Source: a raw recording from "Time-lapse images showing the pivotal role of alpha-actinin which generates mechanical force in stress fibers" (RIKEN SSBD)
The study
The authors compare mouse C2C12 myoblasts expressing an shRNA against all four isoforms of the actin crosslinker alpha-actinin (a knockdown) with myoblasts expressing a non-targeting shRNA. The dataset holds confocal time-lapse of stress fibers, FRAP of GFP-actin, and 4-hour phase-contrast migration movies on fibronectin-coated glass or 2.3 kPa polyacrylamide gel.

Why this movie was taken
It is one of several control recordings in a single-cell migration assay made to compare control and knockdown cells on stiff and soft surfaces. Live cells with the non-targeting shRNA were seeded sparsely on a soft (2.3 kPa) fibronectin-coated gel and grown overnight. Single panel; grey is phase contrast (Nikon BioStation IM, 37 °C, 5% CO2), with no fluorescent marker. 25 frames, 10 min apart, 0 to 240 min; 0.441 µm per pixel, field 353 x 265 µm. No stimulus or drug is recorded. One of 7 focal planes (2 µm apart) is shown throughout. Contrast is fixed, so bright halos can clip; drift and background are uncorrected. Stationary blurred rings or shading are probably optical or out of focus, and field-wide brightness changes probably instrumental (both inferred).

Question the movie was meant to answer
How do individual control cells move and change shape on a soft gel over 4 hours?

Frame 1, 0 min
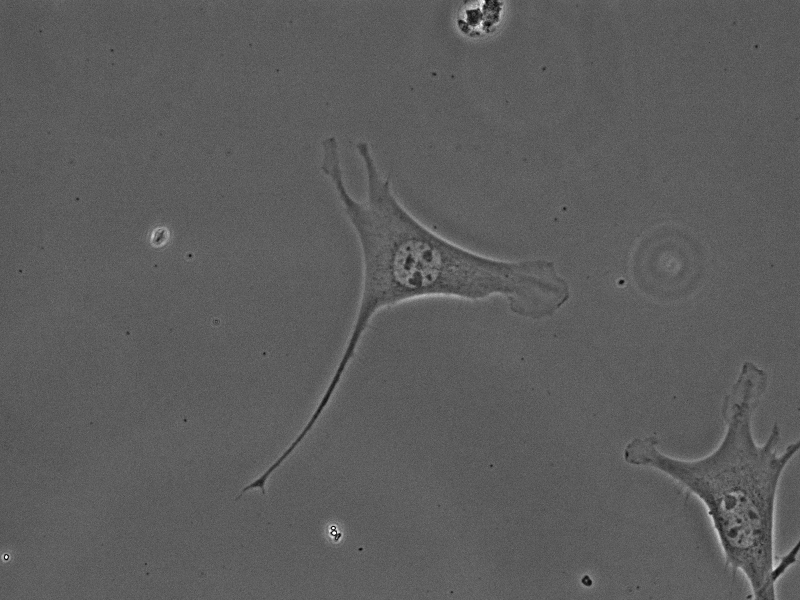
Two control myoblasts, with all their alpha-actinin intact, are pulling on a gel about as soft as a compliant tissue. In crawling cells generally, Arp2/3-driven actin polymerisation pushes out a thin lamellipodium, integrins grip the fibronectin, and myosin II contracts actin bundles crosslinked by alpha-actinin, drawing the body forward and helping the rear detach. Soft gels yield under that traction, and many cell types build weaker adhesions and fewer stress fibres on them. The recording will show how these control cells convert protrusion into travel, the baseline for judging the knockdown.

The central cell is spread and polarised, but with competing arms. One broad arm ends in a thin, flared, lobed sheet, probably an active lamellipodium; two narrower arms reach out on another side; and a tail roughly 100 µm long is still held at its small splayed tip, probably by persistent adhesions. The smooth inward-curving edges between these anchors suggest cortical tension, and the rounded nucleus with dense nucleoli, in a flat body, fits a healthy interphase cell. The neighbour, partly out of view, is also multipolar, with fan-tipped arms and short spikes along its side. A single frame cannot show which arm will win; the broad sheet is the likeliest front.

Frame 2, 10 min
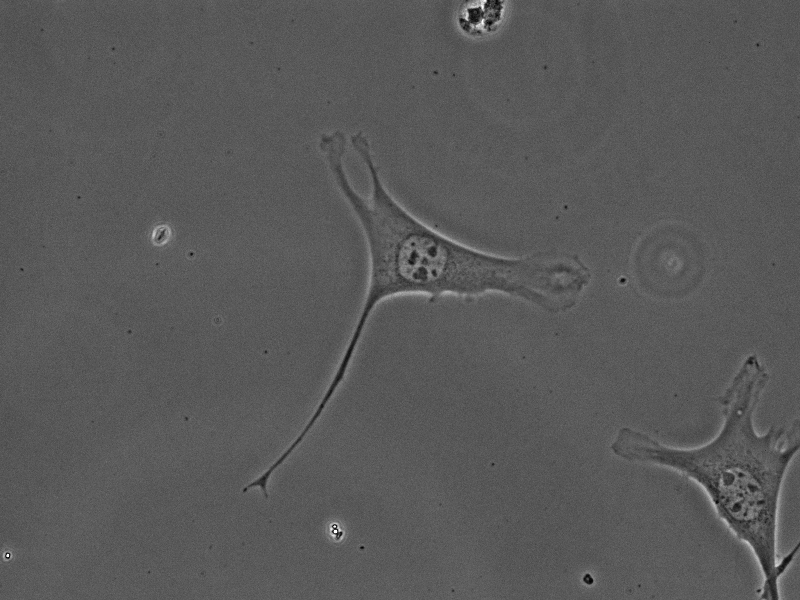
Both myoblasts are pushing their fronts outward, but only the neighbour has brought its body along. Its nucleus moved about 10 µm toward the bases of its two leading arms while its rear narrowed. This fits actomyosin contraction drawing the body forward against adhesions in those arms. One arm lengthened by roughly 6 µm and the other by only a few, so both still compete for direction. The short spikes along its flank have largely gone, probably retracted or absorbed as that edge tightened.

The central cell's broad sheet advanced about 9 µm and lost its sideways lobe, supporting the earlier guess that this is the front. The dense-rimmed patch near its tip may be a membrane ruffle, where the lamellipodium lifts off the gel. Its nucleus shifted only about 2 µm, while the tail tip and the two narrow arms largely kept their hold. The cell is therefore mostly stretching between anchors, with protrusion outrunning rear release.

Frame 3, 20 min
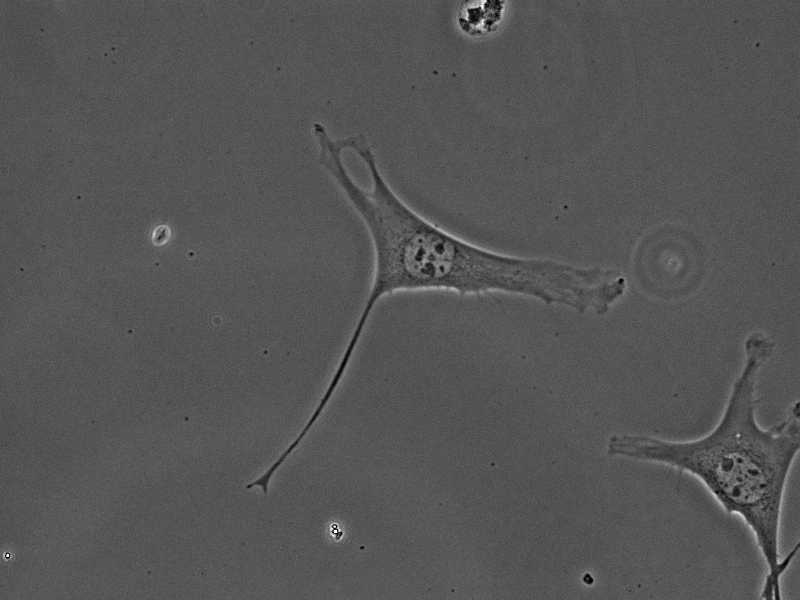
The central myoblast is extending mainly through its broad arm: the front advanced about 14 µm, faster than in the previous interval, while narrowing and becoming ragged. It has reached a particle lying in its path, so the darkest spot at the tip is probably that particle rather than a ruffle. The nucleus followed by only 3 to 4 µm and the tail tip barely moved, so protrusion still outruns rear release and the cell has not yet committed to this direction. On the opposite side, the two narrow arms now enclose an oval gap, as a thin sheet joins their tips. Lamellipodia probably spread sideways and fused or overlapped there, so this side remains active and competes with the front.

The neighbour keeps translocating, its nucleus moving another 8 µm or so toward the arm bases. One arm extended about 10 µm, thinning behind a small fan, whereas the other stalled and became narrower, with lengthwise ridges. These could be membrane folds or actin bundles under tension; phase contrast cannot tell. The extending arm now seems to be winning.

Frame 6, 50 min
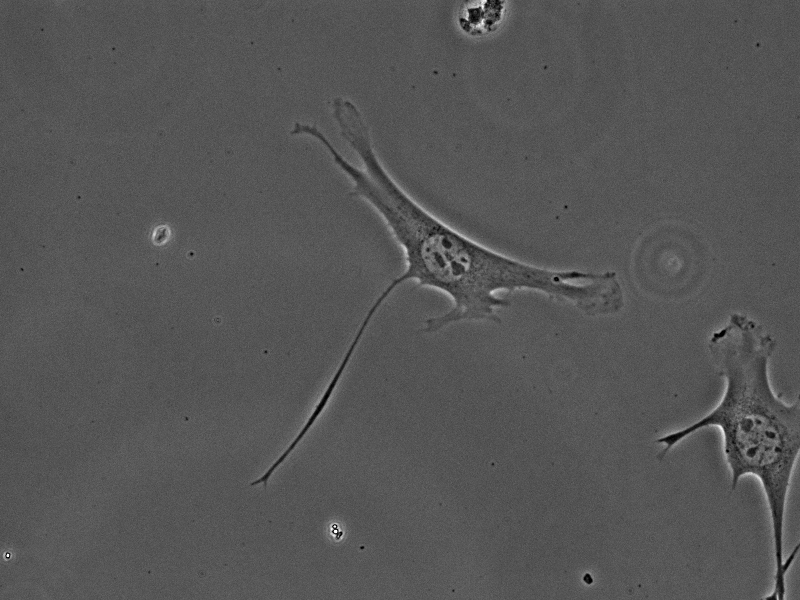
The neighbour is favouring one direction, whereas the central myoblast has no clear lead front. The neighbour's favoured arm broadened from about 12 to 30 µm, forming a flared lamellipodium whose dense edge patches are probably ruffles. Its lateral arm held until 40 min, then pulled back about 25 µm within 10 min, as if its adhesions gave way under stored tension; a shortened, darker arm remains, so competition is reduced rather than over. The nucleus advanced about 18 µm overall toward the favoured arm.

The central cell's front withdrew, re-extended around a cleft and gained no net distance, while the contacted particle moved about 28 µm toward the body, fastest at first, probably through retrograde actin flow plus arm retraction. A new flank lobe spread, then became ragged and narrowed. The bridge between the opposite arms proved transient; one arm grew about 15 µm. With the tail tip still nearly fixed, the nucleus shifted only about 7 µm.

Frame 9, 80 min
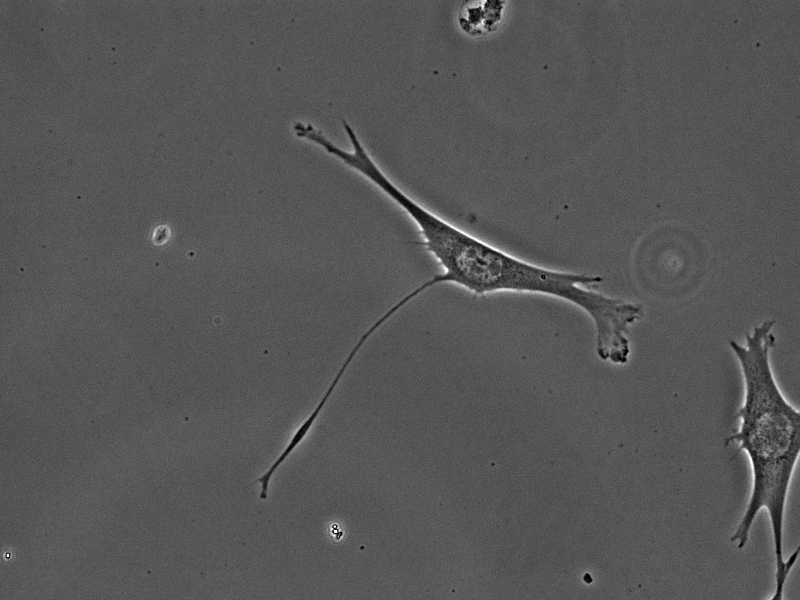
Both myoblasts are probably entering mitosis while still spread. The neighbour's dark nucleoli blurred by 70 min and were gone by 80 min, leaving a granular nucleus; the central cell's are shrinking and fading a step behind. Nearby particles stay equally sharp, so focus is not the cause. Nucleolar disassembly with condensing chromatin, as in prophase, is the likeliest reading, although no DNA marker shows it.

Migration continues meanwhile. The central nucleus moved about 14 µm toward the original broad arm, slowly at first and then about 6 µm per 10 min. The flank lobe was gone by 60 min, and one opposing arm later thinned to a spike and lost about 9 µm. Losing these competing anchors probably let contraction draw the narrowing body forward, leaving fine, probable retraction fibres beside the tail base. The front advanced about 16 µm by 70 min, then partly withdrew as a densely ruffled lobe swung sideways. The tail still holds; its swelling moved toward the tip, possibly as displaced cytoplasm.

The neighbour's lateral arm collapsed by 60 min, but a new arm grew rearward, about 25 µm by 70 min, while the leading sheet narrowed into ragged prongs. Its nucleus advanced only about 5 µm and then stalled.

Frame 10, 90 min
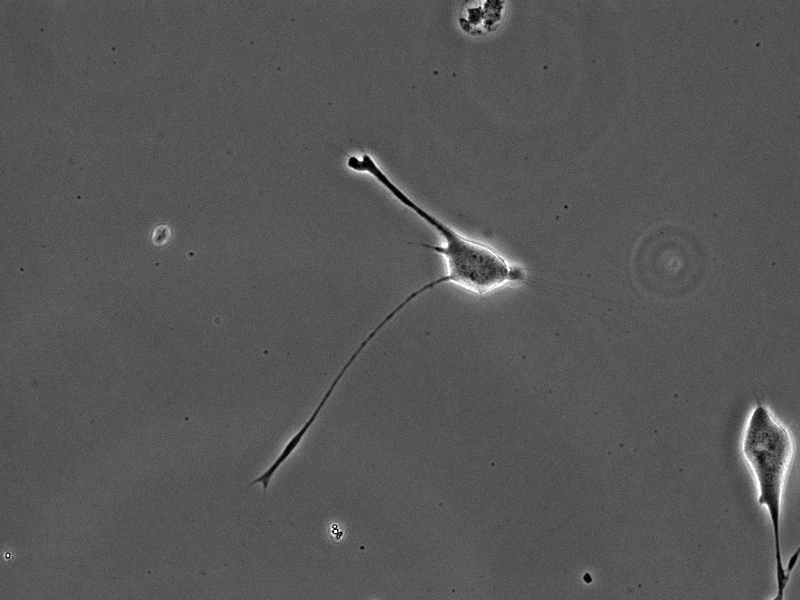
Both myoblasts have abruptly pulled in their protrusions, probably because they are rounding up for mitosis. Their nuclear outlines, still visible at 80 min, can no longer be traced, which fits nuclear envelope breakdown, though the thickening bodies also lower contrast. In HeLa cells, Ect2 leaves the nucleus in prophase and activates RhoA and myosin II, and rounding takes about 14 min (PMC3763371); the retraction here, within one 10 min interval, is similarly fast.

The central cell's broad arm collapsed by about 50 µm to a blunt stump, leaving fine, probable retraction fibres along its former path, while the opposite arm shortened by about 28 µm and thickened at its tip. The neighbour lost its pronged front (about 37 µm) and its new rearward arm (about 20 µm). Neither body moved far; their compact outlines and brighter phase halos suggest they thickened as the arms drained back.

Loss of front adhesions and stronger cortical contraction probably act together, but neither is imaged. The long thin processes held in both cells, the central tail bowing slightly, so detachment was selective. The near-synchrony of two separate cells could reflect sister cells or chance; a shared disturbance is possible, but the nuclear changes make mitosis likelier.

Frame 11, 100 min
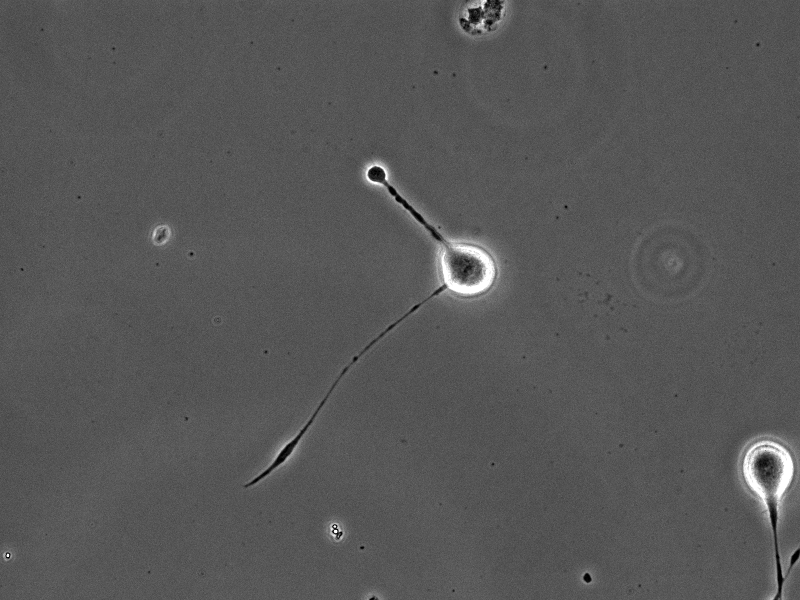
Both myoblasts have gone from withdrawing arms to almost complete mitotic rounding, so directed travel has stopped. The central body is now almost a sphere about 25 µm across, having absorbed its stump and short side spike. The neighbour is a teardrop whose leading end pulled back about 17 µm toward its remaining rear process. Cortical actomyosin tension probably now outweighs adhesion, and the intense halos fit thickened bodies. In animal cells generally, rounding gives the spindle room to assemble and capture chromosomes.

The central cell's opposite arm shortened by about 10 µm and its tip balled up, while both this arm and the tail became beaded. The tail tip lost its splay but stayed nearly in place. Beading suggests membrane tension acting on processes with weakened cytoskeletal support, though the cause is unseen. The retraction fibres are gone, and specks along the former front's path are probably membrane or adhesion remnants; fainter ones lie ahead of the neighbour.

Neither cell shows blebbing, which makes apoptosis unlikely. No metaphase plate can be made out through the thick, haloed bodies, so the exact mitotic stage is unknown.

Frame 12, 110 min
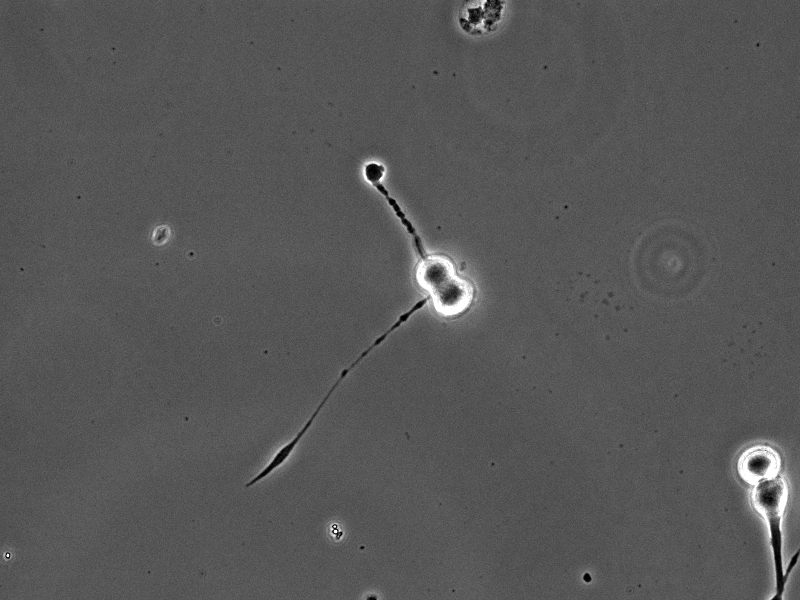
Both myoblasts are dividing: each rounded body has pinched into two lobes, completing the sequence that began with nucleolar loss at 70 to 80 min and rounding from 90 min. In animal cells generally, anaphase spindle signals activate RhoA at the equator, where an actomyosin ring draws in the furrow. The central cell is a dumbbell with a broad waist; the neighbour's lobes meet at a narrow cleft, so it is probably slightly further on, matching its earlier loss of nucleoli. Chromosomes are not resolved, and the waist hides whether the cytoplasm has separated. The near-synchrony could reflect sister cells or chance.

Neither cell let go completely. The central body shifted about 12 µm, roughly toward its tail, while both process tips stayed nearly fixed and beading increased, probably as tension slackened. The neighbour's process joins only one lobe, so its daughters may inherit unequal anchorage. Migration has given way to division.

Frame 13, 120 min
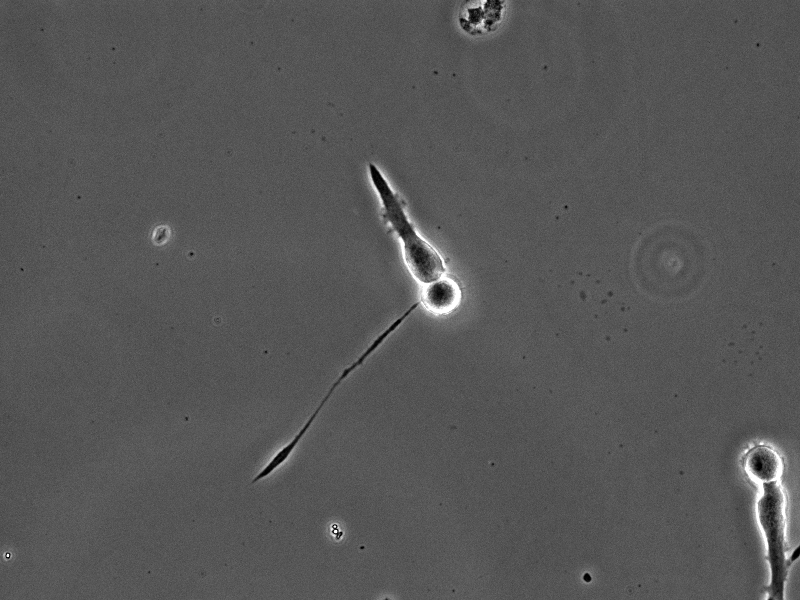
Both myoblasts have nearly finished cytokinesis, and in each pair one daughter is re-spreading while its sister stays round. The central cell's broad waist has closed to a narrow cleft within 10 min, as expected of a contracting actomyosin ring. The daughters still touch, and a midbody bridge may remain, since abscission usually comes later.

The central daughter beside the shorter arm has poured into it: the beads are gone, the arm has widened from about 4 to 10 µm, and its balled tip is pointed again at the same spot. Cytoplasm probably flowed in as cortical tension fell, guided by adhesions that survived mitosis; small side projections suggest renewed membrane activity. In other cultured cells, daughters likewise re-spread along retraction fibres into the mother's footprint (PMC7614879). The neighbour's process-bearing daughter also elongated, while its sister stayed a sphere with short surface projections, supporting unequal anchorage.

Anchorage alone is not enough, though: the round central daughter appears to carry the tail, which thickened only slightly near the body as its tip slipped about 4 µm.

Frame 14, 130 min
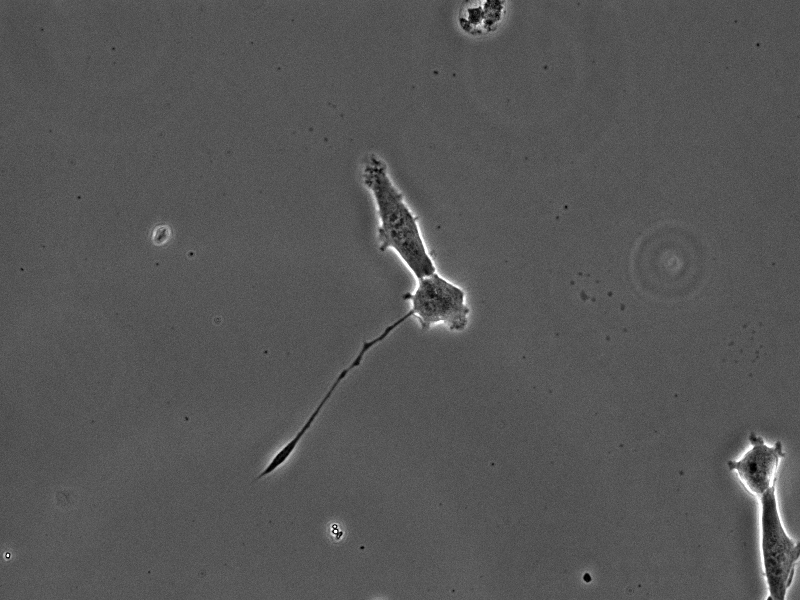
All four daughters are now re-entering the spread state, so the asymmetry at 120 min was a lag of about 10 min rather than a lasting difference. Both round sisters have lost their bright halos and flattened: the central one went from a 17 µm sphere to a polygon about 24 µm across with a ruffled corner, and the neighbour's put out three short, knobby projections. Falling mitotic cortical tension and renewed integrin adhesion probably let actin push outward at several sites, with no front chosen yet.

The earlier-spreading central daughter is already polarised along its inherited arm. Its bulk moved roughly 15 µm into the arm, while the pointed tip advanced about 5 µm and broadened into a ragged, probably ruffling front. The sisters still meet at a narrow junction, so separation remains unproven.

The tail-bearing sister spreads mostly away from its tail, which has kinked and beaded nearby while its tip slipped about 3 µm, suggesting that this anchor carries little tension.

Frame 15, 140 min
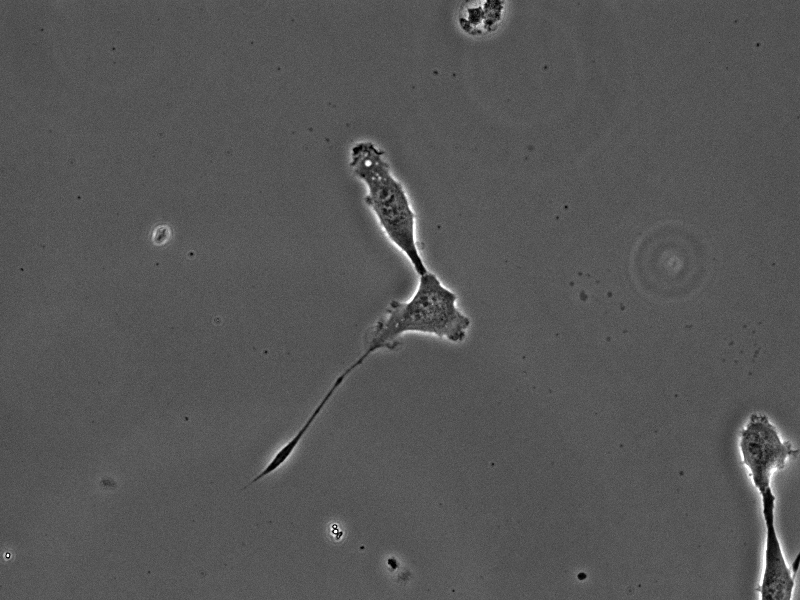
Sister cells in both pairs are now pulling in opposite directions, each turning its contact with the other into a stretched rear. The leading central daughter advanced its ruffling front about 6 µm and tapered behind to a thin stalk. A bright vesicle near that front could be a macropinosome, though phase contrast cannot confirm this. The neighbour's upper daughter advanced about 9 µm, keeping a broadened front projection and a side one but losing the third, while its sister narrowed to a dark neck beside the junction. Whether such pulling hastens separation is unsettled: bridge tension can inhibit abscission in epithelial cells (PMC9730121), yet migrating fibroblast daughters whose midbody has disassembled can rupture their bridge (PMC5823655). Both pairs still look joined.

The tail-bearing daughter has reversed the preference noted at 130 min: it sent a ragged sheet about 24 µm along its tail, absorbing the kink and nearby beads. The tail is straighter, and its fine tip extended about 7 µm. The inherited process is therefore still usable, probably guiding renewed actin protrusion along surviving adhesions, while the opposite ruffled corner persists as a competing front.

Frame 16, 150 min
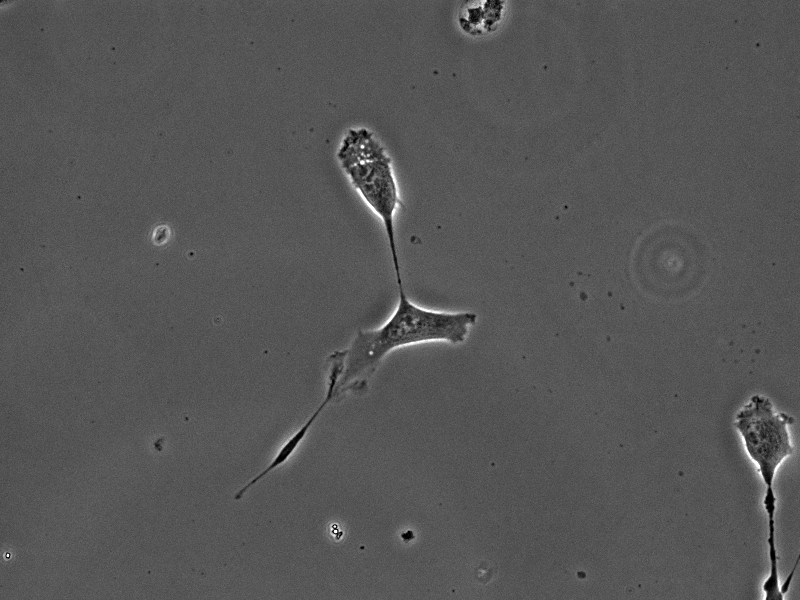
Sister cells in both pairs are crawling apart fast enough to draw their connection into a thin tether, roughly 35 µm long in the central pair and 40 µm in the neighbouring pair. The leading central daughter's front advanced only about 6 µm while its body moved about 15 µm, so the cell shortened into a teardrop as actomyosin probably hauled its rear forward. More bright vesicles now cluster behind its ruffles, consistent with macropinocytosis but not proof of it. A small dense swelling on the central tether could be the midbody; neither pair has visibly severed, so abscission is probably still pending.

The tail-bearing sister extended its thin sheet another 25 µm or so along the tail, splitting into ruffled lobes, and its body followed by roughly 14 µm. Its opposite corner lengthened slightly and remains anchored, so the smooth concave edges probably bear tension among three attachments. The tail tip advanced about 5 µm and became blunt, supporting renewed activity there.

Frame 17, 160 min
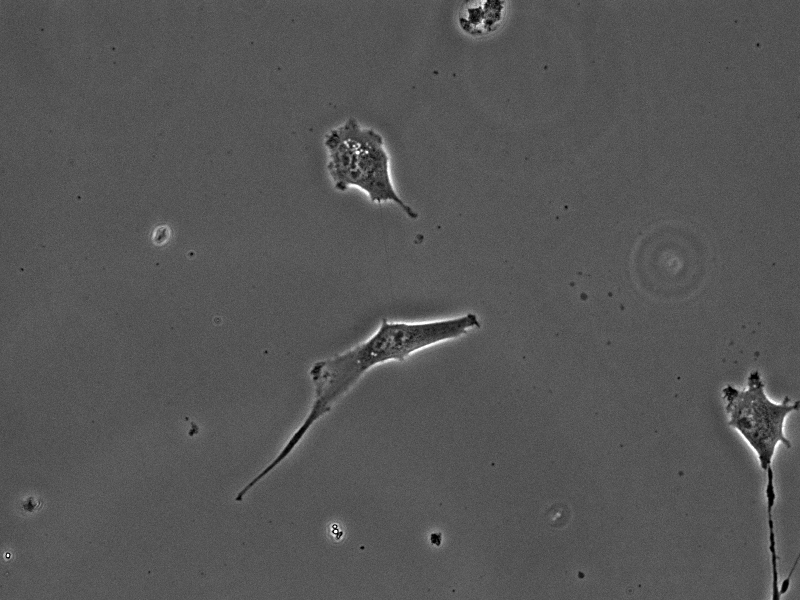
The central sisters have parted: their tether gave way within 10 min. Only an extremely faint line remains below the leading daughter, either a last membrane thread or a retraction fibre, so final severance is likely but not proven. The swelling I suggested was a midbody can no longer be found.

The recoil shows that the tether carried tension. The tail-bearing daughter's pulled-out apex snapped back about 14 µm to a small spur, leaving the cell stretched between its tail and opposite corner. That corner narrowed while holding its place, one sheet lobe withdrew, and the other still ruffles beside the tail; neither end has won. The leading daughter, freed behind, advanced only about 4 µm but broadened, with ruffles at several edges and a new rear-side process about 14 µm long, so its polarity has probably loosened.

The neighbour's upper daughter remains tethered by a thin, beaded strand now at least 58 µm long. It put out several knobby projections, the foremost advancing about 11 µm.

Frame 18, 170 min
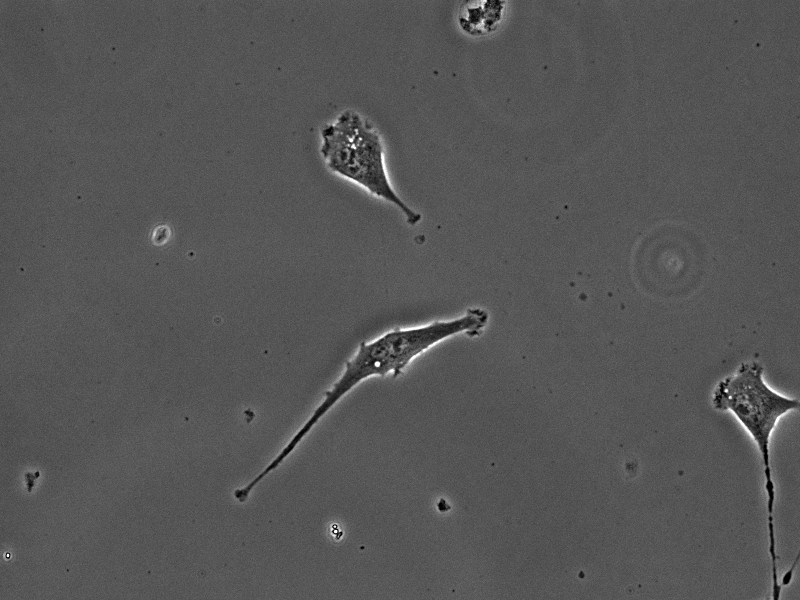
The central sisters, now separate, are settling into different polarity states. The leading daughter has recovered a single front: its side projections were absorbed, its ruffled end advanced about 4 µm, and its new rear-side process kept its grip and became the tail of a teardrop. The loosened polarity at 160 min was therefore brief. Its sister has become a spindle with an active fan at each end. The sheet beside the tail drained back, the opposite corner advanced about 4 µm and flared from roughly 6 to 12 µm, and the tail tip swelled into a small ruffled knob. Opposed traction probably keeps the body between them; the faint line between the sisters is gone.

The neighbour's upper daughter consolidated its knobs into two broad ruffles and a tapering side arm. Its nucleus advanced about 6 µm, and bright vesicles appeared behind one ruffle, possibly macropinosomes. Its beaded tether, now at least 65 µm long, still holds, so abscission appears incomplete there.

